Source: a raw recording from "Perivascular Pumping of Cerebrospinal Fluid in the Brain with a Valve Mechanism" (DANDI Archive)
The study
The authors imaged penetrating branches of the middle cerebral artery by two-photon microscopy in living mice, at two depths (0 and 100 µm), with air puffs to the whiskers to study the blood-flow response to neural activity. The project asks how arterial wall motion could pump cerebrospinal fluid along the spaces around these vessels.

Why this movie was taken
It is one of many recordings in the collection, not chosen for what it shows, and may be uneventful. Living female C57BL/6JRj mouse, 87 days old, cerebral cortex. The depth, 100 µm, comes from the session name; the file's stock description says 0 µm. One grayscale panel: FITC dye in the blood makes vessel lumens bright, so their width reports vessel diameter. The round profile near the centre is the penetrating artery in cross-section; other vessels lie around it. Baseline 0 to 30 s, air puffs 30 to 60 s, no stimulus 60 to 89 s (protocol timing). Each of 178 frames averages 57 raw frames (about 0.5 s), so heartbeat pulsation is not resolved. Fixed contrast, gamma 0.8, enlarged 3x; no motion or bleaching correction. Comb-like edges would be a scan artefact. Scale not recorded.

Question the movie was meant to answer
Does the artery's diameter at this depth change across baseline, whisker stimulation and the period afterwards, and if so how and when?

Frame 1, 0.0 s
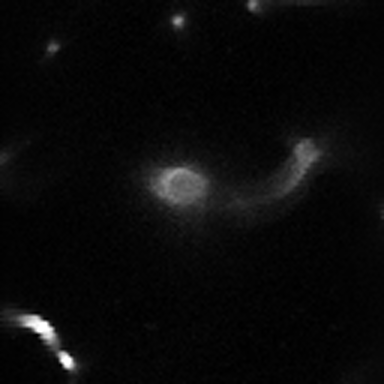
The penetrating artery carries blood from the brain surface down into the cortex, and we see it cut across at about 100 µm depth. FITC marks only the plasma, so the smooth muscle that rings the lumen, the astrocyte endfeet and the fluid-filled space outside them are dark, and wall movement has to be read from the lumen's edge. The lumen is oval, longest toward a dim shoulder on one side, and a brighter crescent lines only about half of its circumference around a dimmer core. Red cells exclude dye, so the core is probably where they stream. A cell-poor plasma layer alone should form a full ring, so the one-sided crescent suggests that the stream is off-centre or the artery runs obliquely.

A curved vessel fades as it nears the artery, so it is probably a branch leaving the focal plane, though the join is not visible. Small spots are probably capillaries in cross-section. The much brighter segments away from the artery may hold plasma with few red cells, but a single frame cannot show that.

Smooth muscle normally holds such arteries partly constricted. In other work, whisker-driven neural activity relaxes it within seconds, widening the lumen and raising flow, which would also squeeze the surrounding fluid space. The puffs test this from 30 s. Now, in unstimulated baseline, the artery is open, giving a first reference diameter; its tone and any slow spontaneous vasomotion need later frames.

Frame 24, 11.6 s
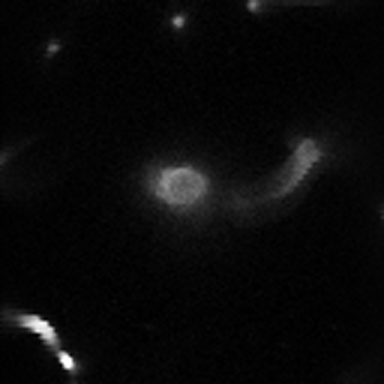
The artery widens very gradually through the first 12 s of baseline, by about 3% in mean width, with no abrupt change. That is several times slower than a relaxation evoked within seconds, so the smooth muscle may be easing its resting tone, or the artery may be recovering from an earlier constriction. The curved vessel broadens slightly too, as a branch sharing that tone would. The artery's edge creeps outward mostly on the shoulder side while the branch-facing side stays put, and the nearby capillaries drift very slightly, so a slow change of focal depth through an oblique lumen could contribute. Any faster vasomotion is within about 1% and hard to see.

The brighter crescent and dimmer core persist, so whatever makes the crescent is a lasting feature of flow or vessel angle. Much of the oval outline comes from the dim shoulder, perhaps out-of-focus lumen where the artery runs obliquely.

The very bright vessel keeps both its brightness and its gap, so the gap is not a passing red cell. The vessel may dip out of focus there, or a stationary cell may sit in it; sustained plasma-rich flow and a stall both remain possible.

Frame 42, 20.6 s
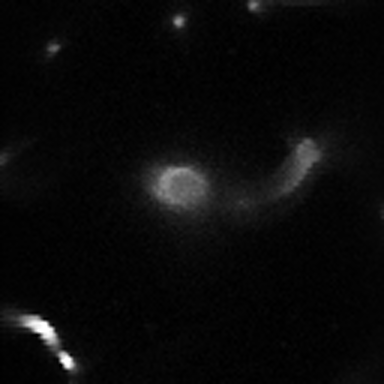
The artery goes on widening slowly, so at 20.6 s its lumen is about 2 to 3% wider than at 12 s and 5 to 6% wider than at the start. The rise is smooth rather than a shift in the latest frame, and lies mostly on the shoulder side and the side next to it, with no movement toward the curved vessel. That vessel widens by a few percent over the same time. Smooth muscle slowly giving up tone in the artery and a branch would do this. In other work, cortical arteries show vasomotion at around 0.1 Hz, but this change has not reversed within 20 s, so it is slower than such a cycle. Because it is lopsided and the capillaries drift slightly, a slow focal shift through an obliquely running artery remains possible.

Puffs have not started, so this change is not a response to stimulation. The baseline should therefore be read as gently rising, and a whisker-evoked dilation must be faster or larger to stand out.

The very bright vessel keeps its gap, which does not separate stall from sustained plasma-rich flow.

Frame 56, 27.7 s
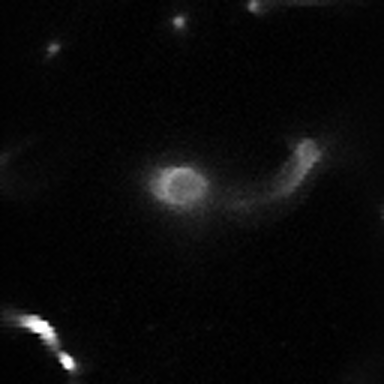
The artery's slow widening levels off, so it ends this stretch of baseline about 5 to 6% wider than at the start and steady to within about 1%. Its smooth muscle has probably settled at a slightly lower tone, though a halt in slow tissue drift would look similar. The outward position of the edge at 20.6 s is kept, so it was not a passing flicker.

Inside that outline the bright crescent stays at nearly the same distance from the centre. Its thickness and the mottling of the core vary between neighbouring frames without moving the wall, probably as the red-cell stream shifts.

The curved vessel also holds its width, and a faint strand reaches from it toward the artery, consistent with a branch, though the join remains unseen. With puffs due at 30 s, this plateau is the best reference: whisker-evoked dilation should move the outer edge on all sides and keep it moved for longer than a few frames.

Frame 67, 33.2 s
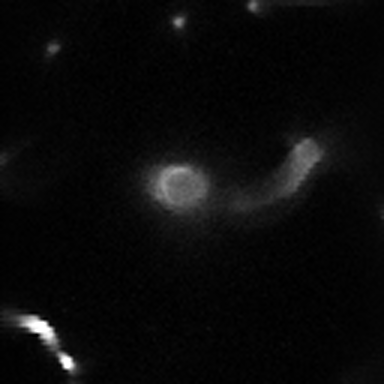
The artery begins to dilate about two and a half seconds after puffs are due to start. It stays on its baseline plateau until about 32 s, then its lumen widens by about 1% at 32.7 s and 5% by 33.2 s, several times the frame-to-frame variation. The outer edge moves out on every side, including the shoulder side and, least, the side facing the curved vessel. An enlargement all round is what relaxing smooth muscle produces.

The curved vessel widens along both its flanks, and the strand toward the artery brightens, so it is probably a branch relaxing with its parent. The capillaries keep their positions and sharpness, and the artery's core keeps its brightness, which argues against a focal shift as the main cause.

In other work, whisker-driven neural activity lowers calcium in arterial smooth muscle just before dilation, which starts within about a second (PMC11369082). The delay here is somewhat longer, perhaps through brain state or the actual timing of the puffs. The timing fits a whisker response, but it must grow or persist to be firmly counted as evoked dilation.

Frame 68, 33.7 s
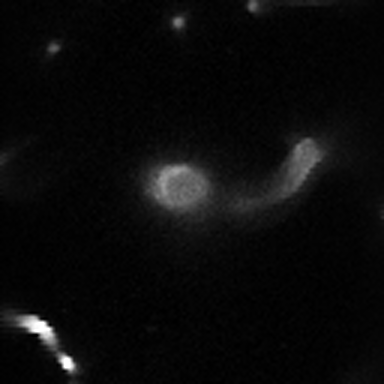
The artery dilates further: within this half second its lumen goes from about 5% to about 8% wider than the late-baseline plateau. The rise continues in the same direction as at 33.2 s and is already much larger than anything the unstimulated artery did between neighbouring frames, so whisker-evoked relaxation of the smooth muscle is now the likeliest explanation. The wall moves most on the shoulder side and the side opposite the upper arc of the crescent, which may reflect the artery's slant or softer surroundings there.

The bright crescent is carried outward with the wall, and the core becomes broader and more mottled without dimming, as expected if more red cells and plasma fill a wider lumen. The curved vessel widens again and the strand toward the artery is clearly brighter, which strengthens the idea of a branch relaxing alongside. The capillaries and the very bright vessel, gap included, stay nearly in place, which rules out a large drift.

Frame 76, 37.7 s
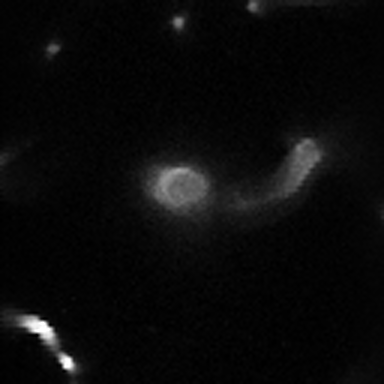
The artery reaches its peak dilation and starts to recover while the puffs are still due to be running. Its lumen is widest at about 34.7 s, nearly 10% wider than late baseline, or roughly 20% in cross-section, and by 37.7 s about half of that gain has been lost. Widening took about two seconds and recovery is slower, so smooth muscle relaxed quickly and is regaining tone gradually.

All sides share in the peak, and the bright crescent moves out and back with the wall. The curved vessel peaks in the same seconds, about 15% wider across both flanks, and narrows only slightly by 37.7 s. The strand toward the artery brightens and then fades, so the two vessels behave as trunk and branch under one relaxing signal.

In other work with 30 s of air puffs, arterioles also peaked within the first 5 s (PMC9780254), but they then widened further while the puffs went on. This artery instead shrinks back, either because the neural drive adapted or because the puffs did not arrive evenly. Widening in a lumen that keeps its brightness, beside sharp capillaries, is hard to blame on focus.

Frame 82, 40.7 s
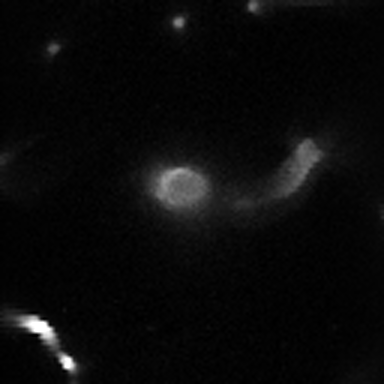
The artery goes on regaining tone about ten seconds into the puff period. Its lumen shrinks from about 4% to under 2% wider than late baseline, a smooth decline rather than a new widening, and the edge draws in on every side, most on the shoulder side. The bright crescent follows the wall inward.

The curved vessel narrows more slowly, from about 12% to a few percent above its own baseline, and the strand toward the artery dims with it. A branch relaxing and recovering a little after its parent would behave like this; in other work, response onsets vary between segments of one arterial tree (PMC8270975), so a small lag is not surprising.

The dilation that began at about 32 s therefore appears as a single episode, with a fast rise and a long tail. Since the puffs are due to continue for another 20 s, the smooth muscle is not being held relaxed by them. Adaptation of the neural response is one explanation, and gaps in the actual air delivery are another; this movie records neither.

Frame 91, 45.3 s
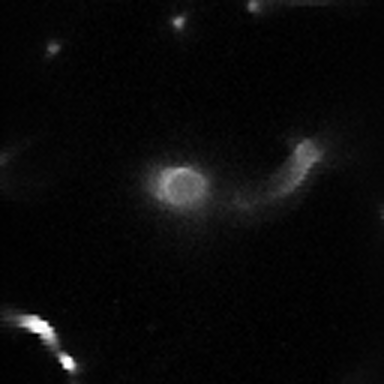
The artery completes its return to baseline calibre with the puffs still due to be running. The last 1 to 2% of widening is lost by about 42 s, and from then to 45.3 s the lumen matches its width just before the puffs, to within about 1%. The edge on the shoulder side ends slightly further in than before the dilation, and the other sides are level. Smooth muscle has therefore probably regained its full resting tone.

The curved vessel also recovers, reaching its pre-puff width by about 43 to 45 s, and the strand toward the artery loses most of its added brightness. Two vessels that widened together have now recovered together, which supports a trunk and branch sharing one change of tone, though the join itself is not seen.

The whole episode lasted about nine to ten seconds, well short of the stimulation period. One rise and fall does not make a rhythm, so spontaneous vasomotion cannot be judged from it, but its start soon after the first puffs were due makes a stimulus-evoked response likelier than chance.

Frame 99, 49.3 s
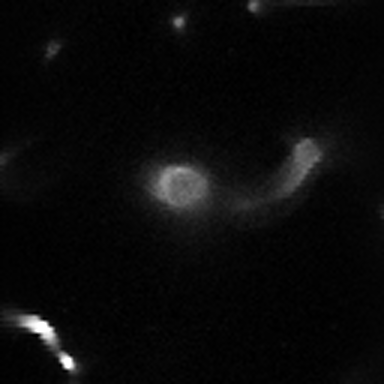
The artery rests at baseline calibre until about 48.3 s and then starts to widen again, nearly twenty seconds into the puff period. Its lumen is about 1.5% wider at 48.8 s and 3% wider at 49.3 s, with the edge moving out on every side. The curved vessel has widened by a similar small fraction by 49.3 s. Smooth muscle may be beginning a second relaxation, though two frames are a weak basis for calling it.

One capillary on the far side of the artery from the curved vessel dims from about 47.8 s and looks mottled and elongated by 49.3 s, at less than half its brightness two seconds before. Its neighbour keeps its brightness and position, so the tissue as a whole has not moved. Red cells exclude dye, so more or slower red cells probably occupy the capillary, though a very local focal change cannot be ruled out. Its brightness varies at other times too, so a link with the artery's widening is only a guess.

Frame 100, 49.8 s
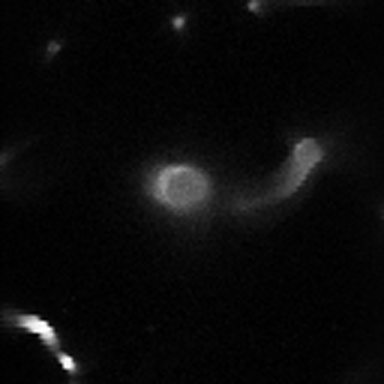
The artery dilates sharply for a second time: in this half second its lumen goes from about 3% to about 8% wider than just before this rise. The outer edge moves out on all sides, and the bright crescent is pushed out with it around a broader, smoother core. A fast drop in smooth muscle tone does this, and the speed matches the first dilation soon after 32 s. The puffs are still due to be running, so a renewed whisker response is likely, though movement or arousal of the mouse could relax the same muscle and neither was recorded here.

The curved vessel widens too, on both flanks, with a rounder far end and a brighter strand toward the artery. That is the joint change seen in the first dilation, and it strengthens the case for a branch.

The dim capillary remains dim, but its neighbour is unchanged in brightness and position. General tissue movement or defocus therefore does not explain the artery's change, and altered red-cell content remains a fair reading of the capillary.

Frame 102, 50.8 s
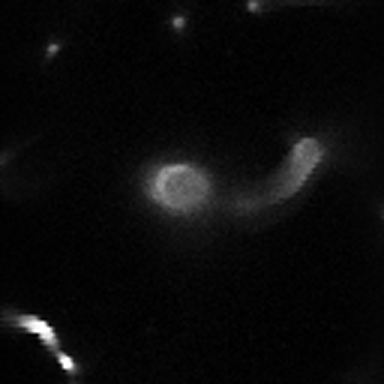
The artery keeps dilating over this second, to a lumen about 12% wider than just before the rise and already wider than at the peak of the first episode. All sides have moved out, least on the side facing the curved vessel, and the bright crescent lies further out still. Smooth muscle is relaxing as fast as before but further, so the second drive, if it is the whiskers, is at least as effective as the first.

The curved vessel reaches about 18 to 20% above its width before the rise and the strand toward the artery brightens again, so trunk and probable branch relax together. A wider arterial lumen should raise flow downstream and press on the fluid space around the wall; neither is seen directly.

The capillary that had dimmed regains its brightness within this second, so its change was brief, as a passing cluster of red cells would be. Its neighbour dims slightly without moving much or blurring, which is within that capillary's usual variation.

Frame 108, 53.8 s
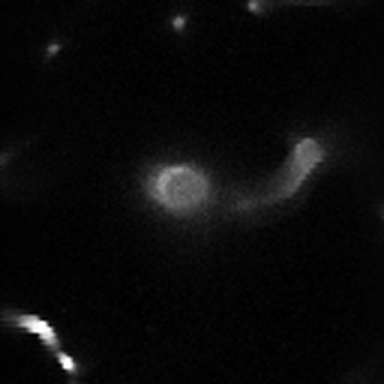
The artery reaches its second and larger peak at about 51.3 s, some 13% wider than just before the rise, or about 28% in cross-section. It stays near that width until 52.8 s, and by 53.8 s it is still about 9% wider, so smooth muscle has begun to regain tone only in the last second. The edge facing the curved vessel and the upper part of the crescent draw in first, while the shoulder side stays out, which may reflect the artery's slant.

The curved vessel peaks at the same time, about 20% wider than before the rise, and then narrows faster than the artery, while the strand between them dims slightly. Sharp capillaries and a steady core brightness throughout mean that this is a real change of calibre in both, not a focal effect.

The capillary that had dimmed earlier fades again at 53.3 s and partly recovers half a second later, while its neighbour stays steady. This is probably passing red cells, and shows that its fading does not follow the artery's width.

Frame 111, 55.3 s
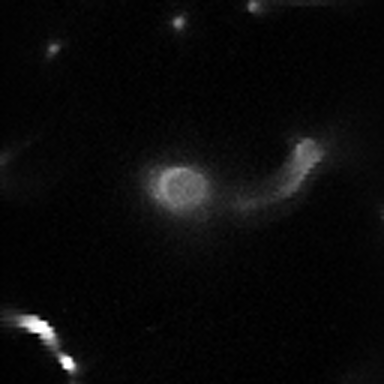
The artery is regaining tone about 25 seconds into the puff period: by 55.3 s its lumen is still about 6% wider than before the second dilation, just under half of the peak gain. The wall draws in on all sides, fastest at the upper part of the crescent and slowest on the opposite side, and the crescent moves in with it. As in the first episode, the fall is slower than the rise, which suggests that the relaxing signal fades or is overtaken by contraction rather than being cut off.

The curved vessel slims in parallel, and faster, to within a few percent of its earlier width by 55.3 s. The strand toward the artery fades from its peak brightness, though it flickers. Joint narrowing supports a shared rise in smooth muscle tone, if this is a branch.

The puffs are due to continue, so for a second time the artery narrows during the stimulation period instead of holding its dilation.

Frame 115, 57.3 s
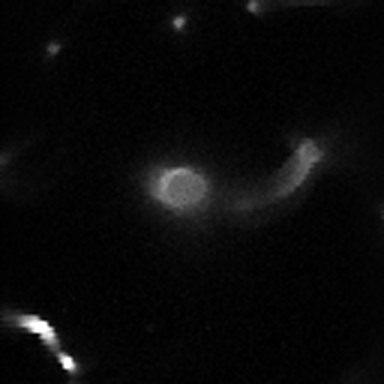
The artery continues to constrict back toward rest, and by 57.3 s its lumen is only about 2% wider than before the second dilation. The upper and branch-facing edges are back at baseline and the last excess lies on the shoulder side and the side opposite the upper crescent. Smooth muscle is therefore regaining tone before the puffs are due to stop, so the end of stimulation is not what ends this dilation.

The bright crescent moves in with the wall, and the core shrinks accordingly, as it should when the whole lumen narrows. The curved vessel is back at its width before the rise, and the strand toward the artery keeps fading. The dilation of both vessels has run a full course in about nine seconds, much like the first one.

Capillary positions are steady, so this narrowing is better read as a change in calibre than as a small focal shift.

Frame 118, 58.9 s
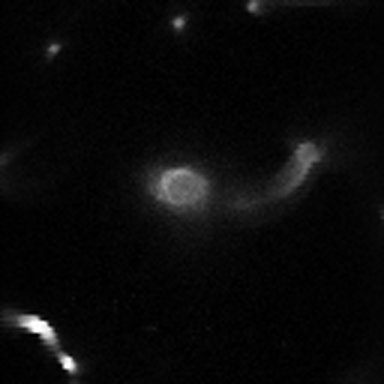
The artery narrows past its pre-dilation calibre, and at 58.9 s its lumen is about 2% smaller than it was before the second dilation. Smooth muscle has probably regained full tone and slightly more, still about a second before the puffs are due to stop. The edge draws in on the shoulder side and the side opposite the upper crescent, while the other two stay at baseline. That lopsidedness resembles the slow widening at baseline and leaves room for a small contribution from focal depth.

The bright crescent sits closer in but still lines only about half of the lumen, so the pattern of flow or slant that makes it has not changed. The curved vessel is slim, slightly below its width before the second dilation. The capillaries and the very bright vessel keep their positions.

Over the puff period the artery has dilated twice and recovered twice, with full rest between. A rebound or further constriction can be judged only after the puffs stop at 60 s.

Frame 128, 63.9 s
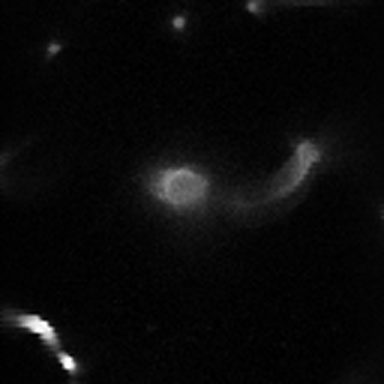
The artery goes on narrowing slowly across the end of the puffs and then levels off, with no step at 60 s. Its lumen loses another 2 to 3% and from about 62 s is steady, about 5% narrower than just before the puffs but no narrower than at the very start of the recording. Smooth muscle tone has probably returned to where it began. A mild post-stimulus constriction, known from other work, is possible, but a slow drift that carries the artery up during baseline and down again after the second dilation would look the same.

The narrowing lies mostly on the shoulder side and the side opposite the upper crescent, while the branch-facing edge holds. The two dilations, by contrast, moved the wall on every side. This slow part could therefore include slight focal movement through an oblique lumen.

The curved vessel stays slim, close to its width early in the recording, and the strand toward the artery fades a little further. There is no delayed dilation so far.

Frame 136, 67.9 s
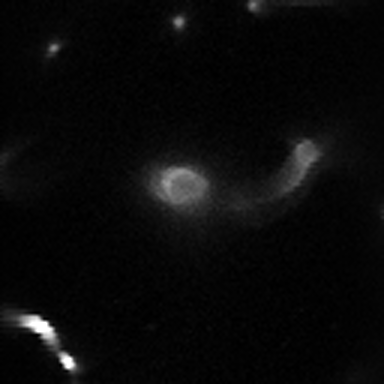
The artery holds its narrower, resting calibre without dilating or constricting, about eight seconds after the puffs were due to end. Its lumen stays within about 1% throughout, including around 65 s, and the bright crescent keeps its distance from the centre, so smooth muscle tone is steady. Small changes in the crescent's thickness come and go between neighbouring frames without the wall moving, probably as the red-cell stream varies.

The curved vessel's width also stays within its usual frame-to-frame variation, and the strand toward the artery is no brighter. Both rose together with the artery in each dilation, so their stillness supports the absence of any delayed response here. It also shows how quiet these vessels can be when no puffs are due.

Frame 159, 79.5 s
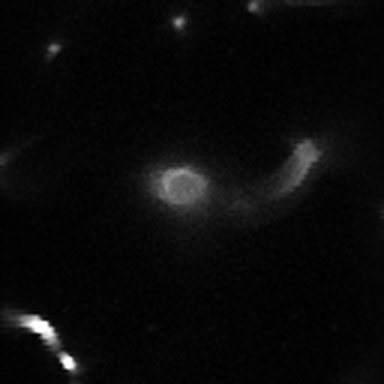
The artery stays at its resting calibre up to about 20 seconds after the puffs were due to end, with no delayed dilation and no further constriction. Its lumen varies by only about 1% around a steady mean, equal to its width at the start of the recording. Smooth muscle tone is therefore stable, and any vasomotion near 0.1 Hz is no bigger than this variation, more than ten times smaller than the puff-period dilations.

The bright crescent keeps its place on the shoulder side and covers about half of the lumen, though its thickness flickers between frames. The curved vessel varies in width by a few percent without any matching change in the artery, and the strand stays dim, as expected while both vessels are at rest.

The capillaries stay in place apart from a very slow drift, so a dilation of the size seen during the puffs would have been visible here.

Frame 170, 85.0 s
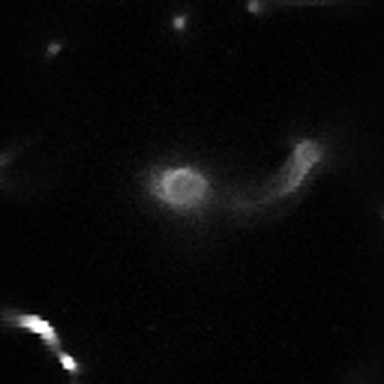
The artery keeps its resting calibre to 25 seconds after the puffs were due to end, so there is still no delayed dilation or further constriction. Its lumen stays within about 1% of the previous stretch, and its edge on each side holds. The bright crescent changes in sharpness and thickness from frame to frame without the wall moving, so this is probably the red-cell stream shifting rather than smooth muscle tightening.

The curved vessel is also at rest, and the strand from it toward the artery stays dim, far below its brightness during the dilations. The capillary on the artery's far side dims in place at about 85.0 s while its neighbour does not. It has faded like this before with the artery both wide and at rest, so passing red cells are the likeliest cause. The join between curved vessel and artery remains unseen.

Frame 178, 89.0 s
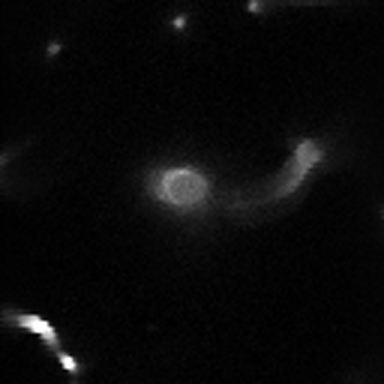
The artery ends the recording near its starting calibre, nearly 30 seconds after the puffs were due to stop. Its lumen widens by about 2% around 86 to 88 s and slips back by 89.0 s, which could be weak spontaneous relaxation but is too small to separate from tissue movement. The curved vessel changes no more than its usual flicker.

Across the movie, the artery dilates twice during the puff period. It widens by about 10% from 32 to 35 s and 13% from 48 to 51 s, recovering over several seconds each time, and nothing comparable happens at baseline or afterwards. The wall moves out all round and the curved vessel widens with it, so smooth muscle relaxation in a trunk and probable branch explains this better than focal movement. The two dilations fit whisker-evoked responses, but no behaviour or exact puff times were recorded. Each should displace fluid around the vessel; in simulations, dilation of this kind drives marked fluid exchange with the surface space (PMC7441569). Any pumping by heartbeat remains untested, because averaging hides that pulsation.

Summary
The penetrating artery feeds blood down into the cortex, and its smooth muscle sets lumen calibre through partial contraction. In other work, neural activity relaxes this muscle, increasing flow and displacing fluid around the vessel. Here the artery widened slowly by about 5% over the first 20 s of baseline and then held steady. During the puff period it dilated twice. The first dilation began at about 32.5 s, peaked near 34.7 s about 10% wider in mean lumen width (20% in area), and was gone by about 42 s. The second began at about 48.5 s, peaked near 51.3 s about 13% wider (28% in area), and was gone by about 58 s. The lumen then settled, from about 62 s, about 5% below its late-baseline width, which is its width at the start. In both dilations the wall moved out on all sides and the curved vessel, probably a branch, widened by about 15 to 20%. The core kept its brightness and the capillaries stayed sharp and nearly in place, so focal shift is not the main cause.

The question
Yes: the artery's diameter changes clearly during the whisker-puff period, as two separate dilations rather than one sustained one. The first starts about two and a half seconds after the protocol's puff onset and the second about 18 s after it. Each rises in two to three seconds and recovers more slowly, before the puffs are due to end. Nothing of that size occurs in the 30 s before or after, when frame-to-frame variation is around 1%. The other recordings opened from this collection, in three mice and at both depths, also widened within a few seconds of 30 s and again between about 46 and 58 s, which favours a stimulus-evoked response. The slow 5% rise at baseline and its loss afterwards are lopsided and may be partly tissue drift. Exact puff times and the animal's movement are not available, so what triggers the second dilation is open.

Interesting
1. The artery recovered fully between two dilations while puffs were due to continue. The puffs may have come in separate bouts, the neural response may have adapted and been rekindled by arousal or movement, or the response may have an early and a late phase, as in awake mice given 30 s of puffs, where smooth muscle calcium fell at about 2.5 s and again at 20 to 30 s (PMC9780254); there, however, dilation grew rather than lapsed (moderate to low confidence in any). The puff trigger record, whisker video and neural calcium imaging would decide.

2. The curved vessel widened and recovered with the artery, and the faint strand between them brightened by about a third each time. A branch sharing its parent's relaxation is likeliest (moderate confidence). A z-stack would show whether they join, and smooth muscle calcium imaging whether both relax.

3. The very bright vessel kept its brightness and gap throughout, even while the artery dilated. It could carry plasma with few red cells, or be stalled around a lodged cell; a dip out of focus could also make the gap (low confidence in any). Line scans, labelled red and white cells, and a z-stack would tell.

